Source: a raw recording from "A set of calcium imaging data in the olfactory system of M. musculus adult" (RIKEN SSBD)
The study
In vivo two-photon GCaMP imaging of the adult mouse olfactory system (sensory neuron cell bodies, their axon terminals in glomeruli, and mitral/tufted cells), comparing activity during nasal airflow and during odors at several dilutions.

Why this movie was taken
It is one of many trials, not chosen for what it shows, and may be uneventful. A living, tracheotomized mouse receives octylamine 1:100 (name and dilution inferred from the file label) for 12 s, with artificial sniffing, one cycle per 0.6 s (inferred). GCaMP3 is in mitral/tufted cells; that these are dendrites in glomeruli is inferred. Stimulus times are not recorded; onset at about 55 s is inferred from other trials of the series, so the end would be near 67 s. Both panels show the same 382 x 24 µm strip, 0.66 µm per pixel. Top: fluorescence (gray), fixed contrast, lightly smoothed. Bottom: blurred dF/F against the mean of 48-53 s: black no change, red +30%, yellow +80%, white +150% or more, blue -25%, cyan -50%. 285 frames, 0.098 s apart, each the mean of 3 scans, cover 48.0-75.8 s of an 81 s recording. No motion or bleaching correction; detector offset not subtracted.

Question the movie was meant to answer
Does fluorescence in this strip change around the odor exposure, and if so when, where and in which direction?

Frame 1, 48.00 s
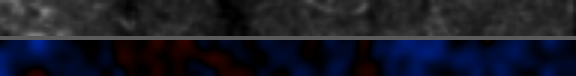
Mitral and tufted cells, the olfactory bulb's output neurons, carry GCaMP3 here, and the strip probably crosses their apical dendritic tufts in several glomeruli. Its finely textured neuropil, with a few brighter curved processes, is broken by dark gaps that may be blood vessels or unlabelled cells between glomeruli. In each glomerulus, axons of sensory neurons sharing one odorant receptor release glutamate onto these tufts. Depolarization opens NMDA receptors and voltage-gated channels, calcium enters, and GCaMP3 brightens. Periglomerular and granule cells feed back inhibition, so odor can also push a cell below its resting firing, and fluorescence can then fall if resting calcium was high enough. Because the mouse breathes through a tracheal tube, nasal airflow is set by the artificial sniff, which can itself drive activity through mechanosensitive or residual odor responses in sensory neurons. Octylamine, an amine, will test which tufts are excited, suppressed or indifferent.

About 7 s before the inferred odor onset, the tufts are near rest: much of the strip sits modestly below its own baseline mean, with small patches slightly above. This could be a low-calcium phase of sniff-locked or spontaneous activity, but slight tissue movement or photon noise would look similar in one frame.

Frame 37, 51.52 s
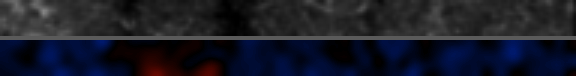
The tufts are still in their pre-odor state, about 3.5 s before the inferred onset, but they are not silent: calcium already rises and falls with the artificial sniff. At the brighter end, around the curved processes and beyond the narrow gap, fluorescence swings together by roughly ±5% about its mean every 0.60 s, and both 48.00 s and 51.52 s fall in troughs. The brighter processes keep their shape and place between peak and trough, and the tufts between the two darkest gaps hardly take part, so movement is an unlikely cause.

Each cycle of airflow therefore probably draws a small glutamate volley from sensory axons before any odor arrives. In other work, patterned airflow alone excites sensory axons in about half of all glomeruli, to different degrees (PMC13116878). Traces of ambient odor could add to it.

The tufts between the darkest gaps instead drift slowly, to about -7% near 48.6 s and up to about +5% around 50.7 s. Spontaneous firing in a glomerulus with little airflow input could do this, but in such dim tissue noise is nearly as plausible.

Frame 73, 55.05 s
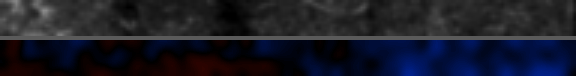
The tufts show no sustained odor response by the inferred onset and keep following the sniff. The brighter end peaks at about 51.8, 52.5, 53.1, 53.7 and 54.3 s and dips between, and the curved-process region and the far block beyond the narrow gap mostly move with it. This supports the airflow-locked activity seen earlier.

One cycle stands out: around 51.9 s the whole far block climbs to about +13%, against roughly +3-8% in its other clear peaks, and is back near baseline by 52.2 s. Tufts just across the gap stay low, so this is not a shared focus shift or photon noise. Tufts sharing one glomerular input probably fired together a little harder on that sniff, helped by spontaneous sensory release or shared excitation within the glomerulus.

The brighter end has its own largest peak, about +11%, at 53.68 s, when the far block gains only about +5%, so the strength of successive volleys varies between glomeruli. At 55.05 s the far block is about 9% below its mean, no lower than in earlier troughs, so this is not odor suppression.

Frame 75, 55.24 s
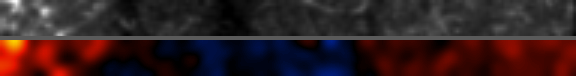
Tufts at both ends of the strip now take up calcium within about 0.2 s, while those between stay near or slightly below baseline. The brighter end leads: at 55.15 s a small spot there is already well above baseline, and by 55.24 s it reaches roughly +70%, with much of the surrounding neuropil clearly raised. The block beyond the narrow gap is still low at 55.15 s, then rises as a whole by 55.24 s, again stopping sharply at that gap. The bright processes intensify in place, which argues against movement.

Synchronous sensory input to separate glomeruli probably drives this, with the lag reflecting differences in input strength or timing. The rise begins in the rising phase of the sniff rhythm seen before odor, so it probably rides on an inhalation, perhaps the first to carry octylamine. The brighter end's mean, about +18%, already exceeds any of its pre-odor peaks, but the far block, about +9%, does not yet, so persistence over the next sniffs is still needed to favor odor. The slight lows between them are no deeper than before, so they do not show inhibition.

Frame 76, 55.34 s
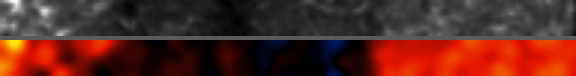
The tufts beyond the narrow gap now fire strongly together. Within 0.1 s, almost the whole block, about 130 µm long, climbs from roughly +10% to +30-45%, well above its weak pre-odor rises. A block this size could be one large glomerulus or two neighbours. The sensory axons there probably release glutamate in one volley, and dendrites sharing that input depolarize together, helped by gap junctions and glutamate spillover known within glomeruli. GCaMP3 responds slowly, so the calcium entry was probably faster than this rise.

Tufts at the brighter end, which led, gain only a little more, so the far block has largely caught up apart from the early hot spot. Tufts between them drift back toward baseline, with small lows left near the curved processes, so there is still no sign of inhibition. Such selectivity and the unchanged texture make a focus shift unlikely. The size and timing now favor odor over another spontaneous burst, though persistence is untested.

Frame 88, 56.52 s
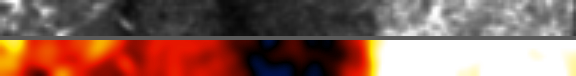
The tufts beyond the narrow gap now respond strongly and persistently, so odor drive is far likelier than another brief burst. They climb in steps: to about +80% by 55.54 s, level at 55.73 s, then to around +150%, the display ceiling, by 56.12 s. Tufts at the brighter end instead rise and partly relax, dipping at 55.73 s and 56.32 s and recovering each time. Both rhythms match the 0.6 s sniff: each inhalation probably brings a fresh glutamate volley. In the far block, calcium and slow GCaMP3 signals add up before they can decay; weaker drive or stronger feedback inhibition could let the brighter end relax.

Tufts between the two darkest gaps join late, reaching about +30% by 56.52 s, perhaps through weaker, lower-affinity input. Around the curved processes, most neuropil stays near or slightly below baseline, no clear suppression. Its rising edge beside the far block may be blur or scattered light.

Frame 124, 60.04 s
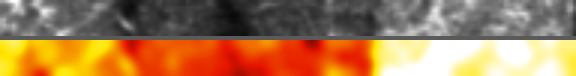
The odor response now spreads to almost all the tufts, and the strongest responders begin to relax. Tufts around the curved processes, near baseline at 56.52 s, rise within half a sniff to about +30% by 56.81 s, hover near +20-35% for two seconds, then climb to about +40-60% around 60 s. They were late responders, not indifferent cells. Their second climb comes as the far block falls, so scattered light from that block is an unlikely main cause. Weaker receptor affinity, slow odor build-up in the mucus or indirect excitation could delay them.

The far block rises past the display ceiling, and its fluorescence peaks near 57.3 s, then falls over successive sniffs. At 60.04 s, a trough between inhalations, it is patchily at about +110-150%. Receptor adaptation or GABAergic inhibition of sensory terminals probably reduces its drive. Tufts at the brighter end instead keep climbing, with troughs near +70% and peaks near +90% by 60 s. Every region except the tufts between the two darkest gaps swings with the sniff, more strongly than before odor. Those tufts sag from nearly +40% to about +20-25% for roughly a second and a half, then recover to about +40%, so their input is steadier or reaches them less directly. No suppression is visible.

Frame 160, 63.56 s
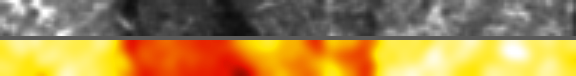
The tufts now diverge in time course while the odor should still be on: the earliest strong responders relax as slower ones keep gaining calcium. Because all but the tufts between the two darkest gaps swing with each sniff, like phases must be compared. Beyond the narrow gap, the block's troughs sink from about +140% near 60 s to about +110% by 63.56 s, while each inhalation still lifts it to about +140%; one small spot stays near the display ceiling. The brighter end climbs until its swings span about +100% to +130%, and tufts around the curved processes reach roughly +50-75%. These opposite trends within an unchanged texture argue against bleaching or a common focus shift.

A uniform fall in odor delivery would not easily explain this, so adaptation or inhibition probably differs between glomeruli. In other mice, raising odor concentration makes glutamate input adapt more in strongly driven glomeruli while recruiting slow build-up in weakly driven ones (PMC8059884), so the divergence may already be present in the input.

Tufts between the darkest gaps hover near +30-45%, and a dip to about +25% at 62.39 s is gone by the next sniff, so it shows no lasting suppression. The unsubtracted offset may understate responses in this dim tissue.

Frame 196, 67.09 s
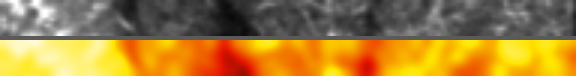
The tufts beyond the narrow gap keep losing calcium while the odor should still be on, whereas those at the brighter end hold theirs. At matching sniff phases the far block is nearly steady until about 64.15 s, then sinks: its peaks fall from about +140% to +85% and its troughs from about +110% to +60%, and its bright branching process dims in place. Each inhalation still raises it, so volleys continue but grow less effective, through receptor adaptation or growing GABAergic feedback. In other mice, reduced glomerular responses after a 30 s odor were traced to the sensory neurons rather than to exhausted release in the bulb (PMC4585128). The decline is slightly uneven, with the hottest spot highest throughout.

The brighter end keeps swinging between about +95% and +125-130%, so odor probably still reaches the nose and general bleaching is unlikely. Tufts around the curved processes have stopped climbing and ease slightly; their peaks come about 0.1 s after those at the brighter end, a small glomerular difference in timing. Tufts between the darkest gaps wander between about +25% and +65%, without the sniff rhythm or a clear trend. At 67.09 s, no abrupt, shared fall yet marks odor offset.

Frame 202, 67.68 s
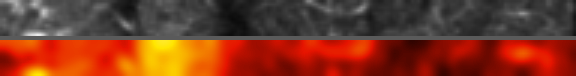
Most tufts now lose calcium together, the abrupt shared fall expected at odor offset and close to the inferred time. Beyond the narrow gap, the block drops from about +50-80% to mostly +5-25%. Tufts around the curved processes sink to about +15-30%, and the brighter end, which had held above +95%, falls to roughly +30-45%. All three start down together and are half-way by about 67.4 s. A sniff peak is due near 67.5-67.6 s, and in all three it is missing. An effective volley therefore probably failed on that cycle, leaving calcium clearance and GCaMP3's decay to set the pace. Odor removal or a brief interruption of airflow as valves switch would do this; adaptation alone would hardly end so synchronously.

Tufts between the two darkest gaps do the opposite: they climb from about +45% to +70-80% by 67.28 s and stay near +65%. Relief from lateral inhibition by neighbouring glomeruli could produce such an off-response, as could a distinct late sensory input. However, their climb begins near 67.0 s, before the neighbours have fallen far, and they came close to this level at 64.1 s, so a slow fluctuation is not excluded. Persistence over further sniffs would strengthen the off-response reading.

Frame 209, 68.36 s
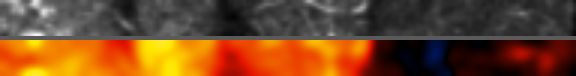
The tufts on the two sides of the narrow gap now part ways after the probable odor offset. The shared decline lasts until about 67.8 s at the brighter end and 67.97 s around the curved processes. Then a sniff takes effect again: the brighter end climbs from about +30% to +60% by 68.16-68.26 s, and the curved-process tufts follow, from +15% to about +50% by 68.36 s. This peak comes about two cycles after the last one during odor, so the rhythm went on and just one sniff failed to raise calcium. The far block hardly responds, sinking to about +5%, with small spots still higher.

Tufts between the darkest gaps stay near +60-75%, so their late rise persists. Together these look like off-responses, perhaps from released lateral inhibition or sensory neurons firing at odor removal. Mitral and tufted dendrites in other mice show odor-offset activity that differs from the odor response and may reflect released inhibition (PMC13066794). Residual odor is possible, but the far block, the strongest early responder, should then respond too unless it is adapted or inhibited. Its few spots below baseline resemble pre-odor lows, so suppression is unproven. The sharp border argues against a focus shift.

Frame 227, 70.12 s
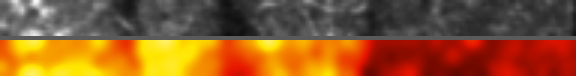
The tufts continue to follow the sniff even though the odor has probably ended. Calcium at the brighter end and around the curved processes peaks about every 0.6 s, from 68.3 s to 70.1 s, at roughly +60-70% and +50-60%, and falls to about +45-58% and +37-46% between peaks. The cycle length is the one seen before odor, but the swings are larger and ride on a raised level. Each inhalation probably still brings a glutamate volley, either from residual octylamine or from airflow, perhaps amplified by relief from inhibition. Relief alone would not set this rhythm.

The far block sits at baseline, within about ±2% in its troughs until 69.2 s, then rejoins the same rhythm, peaking near +14% at 69.5 s and +20% at 70.12 s and falling back between. Its growing peaks suggest recovery from adaptation or inhibition, and its brief lows show no lasting suppression.

Tufts between the darkest gaps dip from about +78% to +55% by 68.85 s, return to about +80%, and stay high at 69.83 s while their neighbours fall. This different timing argues against a shared sniff-linked focus shift, though local movement remains possible.

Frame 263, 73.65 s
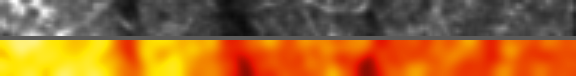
The tufts stay well above rest about 6 s after the probable odor offset, and those beyond the narrow gap recover further. At nearly the same sniff phase, the far block climbs from +15-30% to about +35-45% by 71.88 s, then roughly levels off. Tufts at the brighter end rise to peaks of about +85-100% and hold. Airflow before odor gave only small ripples around rest and no such sustained calcium, so residual octylamine in the mucus or tubing may still drive sensory axons, or sniff-evoked excitation may be enhanced. The far block's gradual return fits receptors recovering from desensitization or release from GABAergic inhibition.

Tufts around the curved processes instead ease to peaks of about +45-55%, so one shared change in delivery is not enough. Those between the darkest gaps wander slowly, without the sniff rhythm: from about +80% to near +50% at 70.8 and 71.8 s, then back to about +90% at 73.1 s and +70% by 73.65 s. Their activity after offset is high but unsteady, as if set within their own glomerulus rather than by each inhalation. Slow focus drift could contribute, but hardly explains these different courses.

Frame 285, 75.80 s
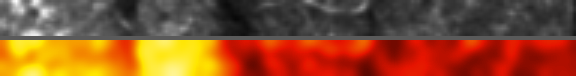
The tufts still follow the artificial sniff about 9 s after the probable odor offset, so the apparent fall by 75.80 s is mostly a trough between inhalations. The far block drops from about +35-45% to +20% at 74.04 s, returns to about +43% at 74.33 s, then swings again; the curved-process region and the brighter end move with it. Peak for peak, the brighter end (about +90-95%) and the far block (about +45%) do not decline over these last cycles, and the curved-process tufts ease only slightly. Sensory volleys therefore probably continue, driven by residual octylamine or by airflow acting on more excitable glomeruli, with calcium partly clearing between them.

Tufts between the darkest gaps instead climb to about +100% by 75.0-75.3 s and stay near +90% through the others' trough. This exceeds their level during odor and shows no clear sniff rhythm, suggesting slow disinhibition or recurrent excitation within their glomerulus, although slow focus drift in this dim tissue remains possible. No region has returned to rest, so full recovery is not shown.

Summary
Mitral and tufted cells receive sensory glutamate in glomeruli, and their GCaMP3 reports the resulting calcium, shaped by local inhibition. Identifying the signal as glomerular dendrites remains an inference. Before 55 s most tufts already followed the artificial sniff, swinging by about ±5% every 0.60 s. From 55.15-55.34 s, both ends of the strip took up calcium. The block beyond the narrow gap climbed stepwise at the sniff rhythm to about +150%, the display ceiling, by 56.12 s, probably because successive volleys summed; its fluorescence peaked near 57.3 s. Slower tufts joined over the next seconds, and by 60.04 s nearly all were raised. The far block then relaxed while the brighter end climbed and held, swinging between about +95% and +130%, consistent with glomerulus-specific adaptation or inhibition. Around 67.1-67.7 s most tufts fell together and one expected sniff peak was missing, probably at odor offset, while the tufts between the two darkest gaps rose. By 68.2-68.4 s the sniff rhythm was back at the brighter end and around the curved processes, and later, more weakly, in the far block. Nothing had returned to rest by 75.80 s.

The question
Yes: calcium rises strongly around the inferred exposure, from about 55.15 s. It rises first at both ends (55.24 s), then almost everywhere (60.04 and 63.56 s). Most tufts fall near 67.1-67.7 s; at 68.36 s the far block is near baseline while the other regions are high. The response is excitatory; the far block's brief dips after offset are no deeper than its pre-odor sniff troughs, so suppression is not shown. Two further octylamine trials of the same strip show the same onset and offset times to within about 0.1-0.2 s in the far block and the brighter end, and the same main pattern, so these changes are tied to the trial's timing and not chance bursts. Attribution to octylamine itself is still only partial: stimulus times are inferred and none of these three trials is an air-only control. Sideways drift is negligible (about 0.2 µm or less), but focus drift is not excluded. Amplitudes are approximate because the detector offset remains.

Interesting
1. Tufts between the darkest gaps rise as their neighbors fall (67.28 s), later exceeding their odor-period level (about +100% by 75.11 s), and show little sniff rhythm. Both repeat trials also show them higher after offset than during odor, but there the rise begins about 0.5 and 1 s later. This may be an off-response from released lateral inhibition, as suggested for odor-offset activity in other mice (PMC13066794). I am fairly confident of the sustained rise, less of its start and cause. Add a calcium-insensitive label to exclude focus changes, then block GABA receptors locally.

2. The far block peaks early and relaxes while the brighter end climbs, then nearly reaches baseline after offset and partly recovers. Both repeats agree. Receptor adaptation or presynaptic inhibition could explain this; in other mice glutamate input itself can adapt in strongly driven glomeruli and build slowly in weak ones (PMC8059884). I am confident of the divergence, not of its cause. Image axon terminals and tufts together across dilutions, with and without GABA-B block.

3. Sniff-locked calcium is present before odor, larger during it and still larger than at rest afterwards, yet one peak, near 67.55 s, is missing in all three trials. Airflow responses, residual odor and a brief airflow interruption at valve switching could contribute. The rhythm and the missing peak are fairly certain, their sources are not. Log sniff and valve times, measure odor with a photoionization detector, and pause sniffing after offset.

